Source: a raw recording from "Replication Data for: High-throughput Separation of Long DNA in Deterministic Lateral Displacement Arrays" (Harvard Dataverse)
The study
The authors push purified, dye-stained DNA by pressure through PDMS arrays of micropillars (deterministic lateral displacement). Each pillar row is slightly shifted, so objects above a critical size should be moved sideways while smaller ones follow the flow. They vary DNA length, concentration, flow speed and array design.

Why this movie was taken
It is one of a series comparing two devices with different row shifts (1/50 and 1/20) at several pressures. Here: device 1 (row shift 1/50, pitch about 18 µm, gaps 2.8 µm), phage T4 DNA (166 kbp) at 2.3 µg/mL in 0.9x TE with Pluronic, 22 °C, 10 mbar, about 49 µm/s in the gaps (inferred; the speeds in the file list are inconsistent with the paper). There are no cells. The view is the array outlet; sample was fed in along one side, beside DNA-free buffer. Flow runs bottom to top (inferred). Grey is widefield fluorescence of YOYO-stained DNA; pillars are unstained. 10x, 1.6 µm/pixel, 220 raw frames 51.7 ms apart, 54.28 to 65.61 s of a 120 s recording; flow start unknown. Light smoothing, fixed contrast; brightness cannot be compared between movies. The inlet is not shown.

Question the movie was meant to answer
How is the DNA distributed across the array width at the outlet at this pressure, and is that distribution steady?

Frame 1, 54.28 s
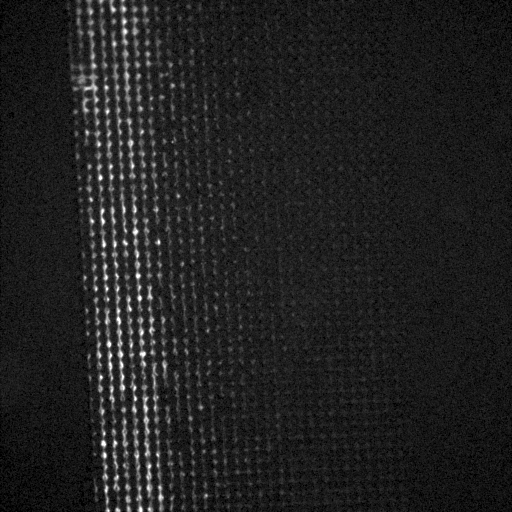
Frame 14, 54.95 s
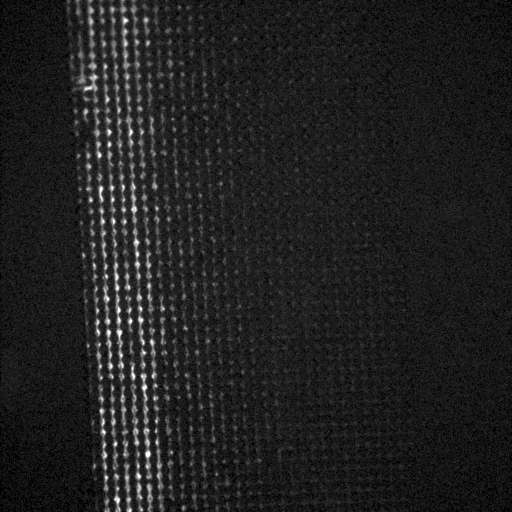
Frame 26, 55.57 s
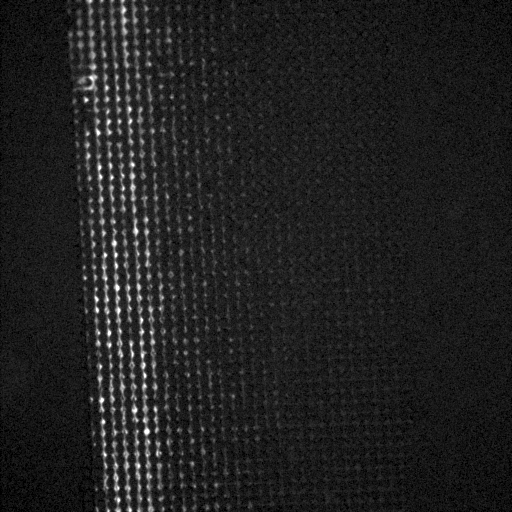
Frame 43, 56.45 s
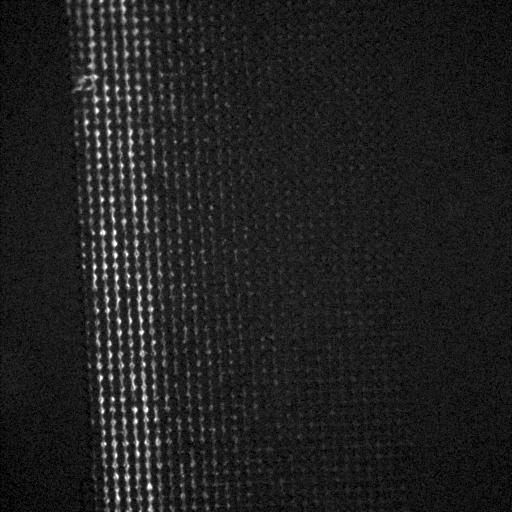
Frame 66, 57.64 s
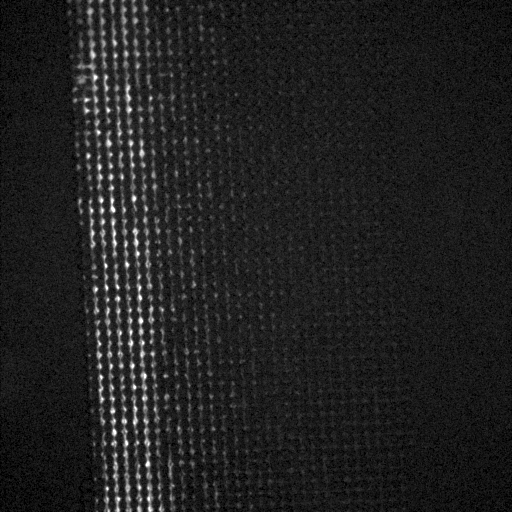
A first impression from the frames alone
DNA moves more slowly only where it is crowded, and the sparse outermost lane argues against a pure edge effect. Seen: tracked DNA moves at about 55-60 µm/s in the core and about 75-80 µm/s at the inner flank and in the tail. One isolated patch in the nearly empty outermost lane, closer to the edge than the core, moved at roughly 70-75 µm/s before slowing near the plug. Low speed therefore seems to go with crowding more than with nearness to the edge, although that rests on one patch. Inference: DNA may raise its own local resistance so that flow diverts into dilute lanes, or bumped coils may ride in slow fluid beside pillars. If resistance is the cause, DNA alters the flow that sorts it, which rigid-sphere design rules leave out. Slow fluid near pillars would not need crowding.

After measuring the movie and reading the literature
Slow DNA lanes do not need crowding
In this DNA-sorting chip the crowded lanes near one wall really do move about 10-20% slower than the dilute tail, but in two of two recordings at higher pressure sparsely filled lanes are the slow ones, so crowding is not needed for slowness; the cause remains unknown.

The proposed cause, crowding, fails in the two other movies where it could be examined, but the test that would settle the 10 mbar case, beads or dilute DNA in the same lanes, does not exist in this dataset. My own first alternative, lane position beside the wall, also failed as a general rule.

The observation itself is real in this movie. DNA in lanes 1-2 moves at 60.8±0.8 µm/s, in lanes 3-4 at 65.6±1.1, in the brightest lane (5) at 68.3±0.9, and in lanes 7-8 at 76.1±0.6. The nearly empty wall lane runs at 73.1±1.8. Known synthetic speeds were recovered within 4%. The slow zone is still present 500-700 µm upstream of the plug, though the contrast narrows there.

In two of two device-1 movies at higher pressure, slowness and crowding come apart. At 50 mbar lanes 1-2 hold a third of the peak brightness, and at 100 mbar about 5% and 24%, yet they are slower than the brightest lane: 10 of 10 lane-by-time-block comparisons at 50 mbar, and 7 of 10 at 100 mbar with three unmeasurable. At 50 mbar dim lanes 10-13 also move at about half the speed of lane 8, with clean correlation peaks in lanes 10-11. Speed correlates with brightness negatively at 10 mbar and positively at 50 and 100 mbar.

Against a simple wall explanation: lane number explains 89% of relative speed in lanes 1-8 but 1% in lanes 1-12; the wall lane is fast; and the opposite wall shows no slow zone at 10 mbar, on weak signal. Against excluding crowding altogether: the higher-pressure movies are at higher shear, and the within-lane test at 10 mbar was weak. The cause is therefore untested. DNA transport mode or a fixed near-wall flow pattern are the leading guesses, and both may act.

Could processing produce this? Lane sums are 9 px wide on an 11 px pitch, so neighbouring lanes share some light, which would blur differences rather than create them. Smoothing and fixed contrast do not move features in time. At 100 mbar DNA crosses about two rows per exposure, so those speeds are coarser. Each movie is one 11 s excerpt, brightness is compared only within a movie, and earlier or later behaviour is unknown.

In the parts read, the paper gives lateral intensity profiles and one mean speed per pressure. The nearest opened work is on wall-disturbed flow in such arrays (PMC11506467). What remains new is only the lane-by-lane speeds at three pressures. Interest is low.

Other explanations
1. DNA transport mode or displacement rank, about 40%. For: slow lanes 10-13 at 50 mbar are far from the wall and are not slow at 10 mbar (about 74-77), so a fixed flow pattern cannot explain them. Against: lane 0 is fast at 10 mbar; sideways offset from the lattice does not track speed at 10 mbar (lane 1 -0.07 px and slow, lane 6 -0.74 px and fast). Size-dependent velocity is theory only (PMC12177873).

2. Fixed near-wall flow, edge geometry, channel height or fouling, about 35%. For: relative speeds of lanes 1-8 nearly overlay at three pressures; irregular lane spacing at the wall (9.7 and 10.7 px against about 11). Against: wall lane fast; no slow zone at the opposite wall at 10 mbar (weak signal); does not explain lanes 10-13 at 50 mbar; a plain no-slip wall would not reach 6-8 lanes.

3. Crowding raises resistance (first reader's idea), about 12% as the main cause at 10 mbar. For: rho -0.75 there, and a fast, nearly empty lane 0. Against: sign reversed in 2 of 2 other movies. Not excluded: shear at higher pressure could weaken a crowding effect seen only at 10 mbar, and the within-lane test (rho -0.11, p 0.28, n=99, lanes 1-5) had low power.

4. Visible plug, about 8%: the slow zone persists about 500-700 µm upstream, though the contrast narrows there; unseen plugs possible.

5. Correlation or averaging artefact, about 5%: synthetic control passed.

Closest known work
Nearest opened: PMC11506467 (passages): uncorrected DLD side walls disturb streamlines and velocity near the edge and promote blockage. Same: near-wall flow disturbance. Differs: cells, flow mostly simulated, no DNA, no lane transit speeds.

PMC12177873 (passages): theory that average velocity in a slanted DLD lattice depends on particle size. Differs: rigid spheres, no measurement in lanes.

PMC9611613 (source): same data; displacement and stream stability, no lane speeds found.

PMC6110767 (passages): µPIV of local velocity and flow-lane width in a sieve-based device; much larger scale, no DNA.

PMC10603618, PMC10893274 (passages): concentrated DNA waves in pillar arrays; resistance changes at wave onset. Not a dilute, steady stream.

PMC5827740 (abstract only): polymer in the carrier fluid changes DLD critical size.

Left as new: only the lane-by-lane transit speeds of DNA in this device at three pressures, without an established cause.

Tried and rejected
- Lane position as the general rule: R² 0.89 for lanes 1-8 but 0.01 for lanes 1-12, or 0.40 without the 50 mbar movie. Withdrawn as a general explanation.
- Dismissing lanes 9-13 at 50 mbar as tracing error: rejected for lanes 10-11, whose correlation peaks are clean. Beyond lane 13 signals are weak and estimates jump.
- 100 mbar lanes 9-12: 596, 544, 541, 536, slower than lane 8 (633) and dimmer than lane 5 (573).
- Opposite wall at 50 and 100 mbar: correlations 0.08-0.17, too weak to judge; peaks at 344 and 687 are lag-grid values.
- Lag slope over 2-6 rows: too noisy in dim lanes.
- Within-lane density against speed: no effect, low power.
- Sideways lane offset at 50 and 100 mbar: residuals up to 2 px, unreliable.
- Device 2 movie: too sparse for a crowding test.
- 500 mbar movie not opened: about 12 rows per frame at the listed speed.

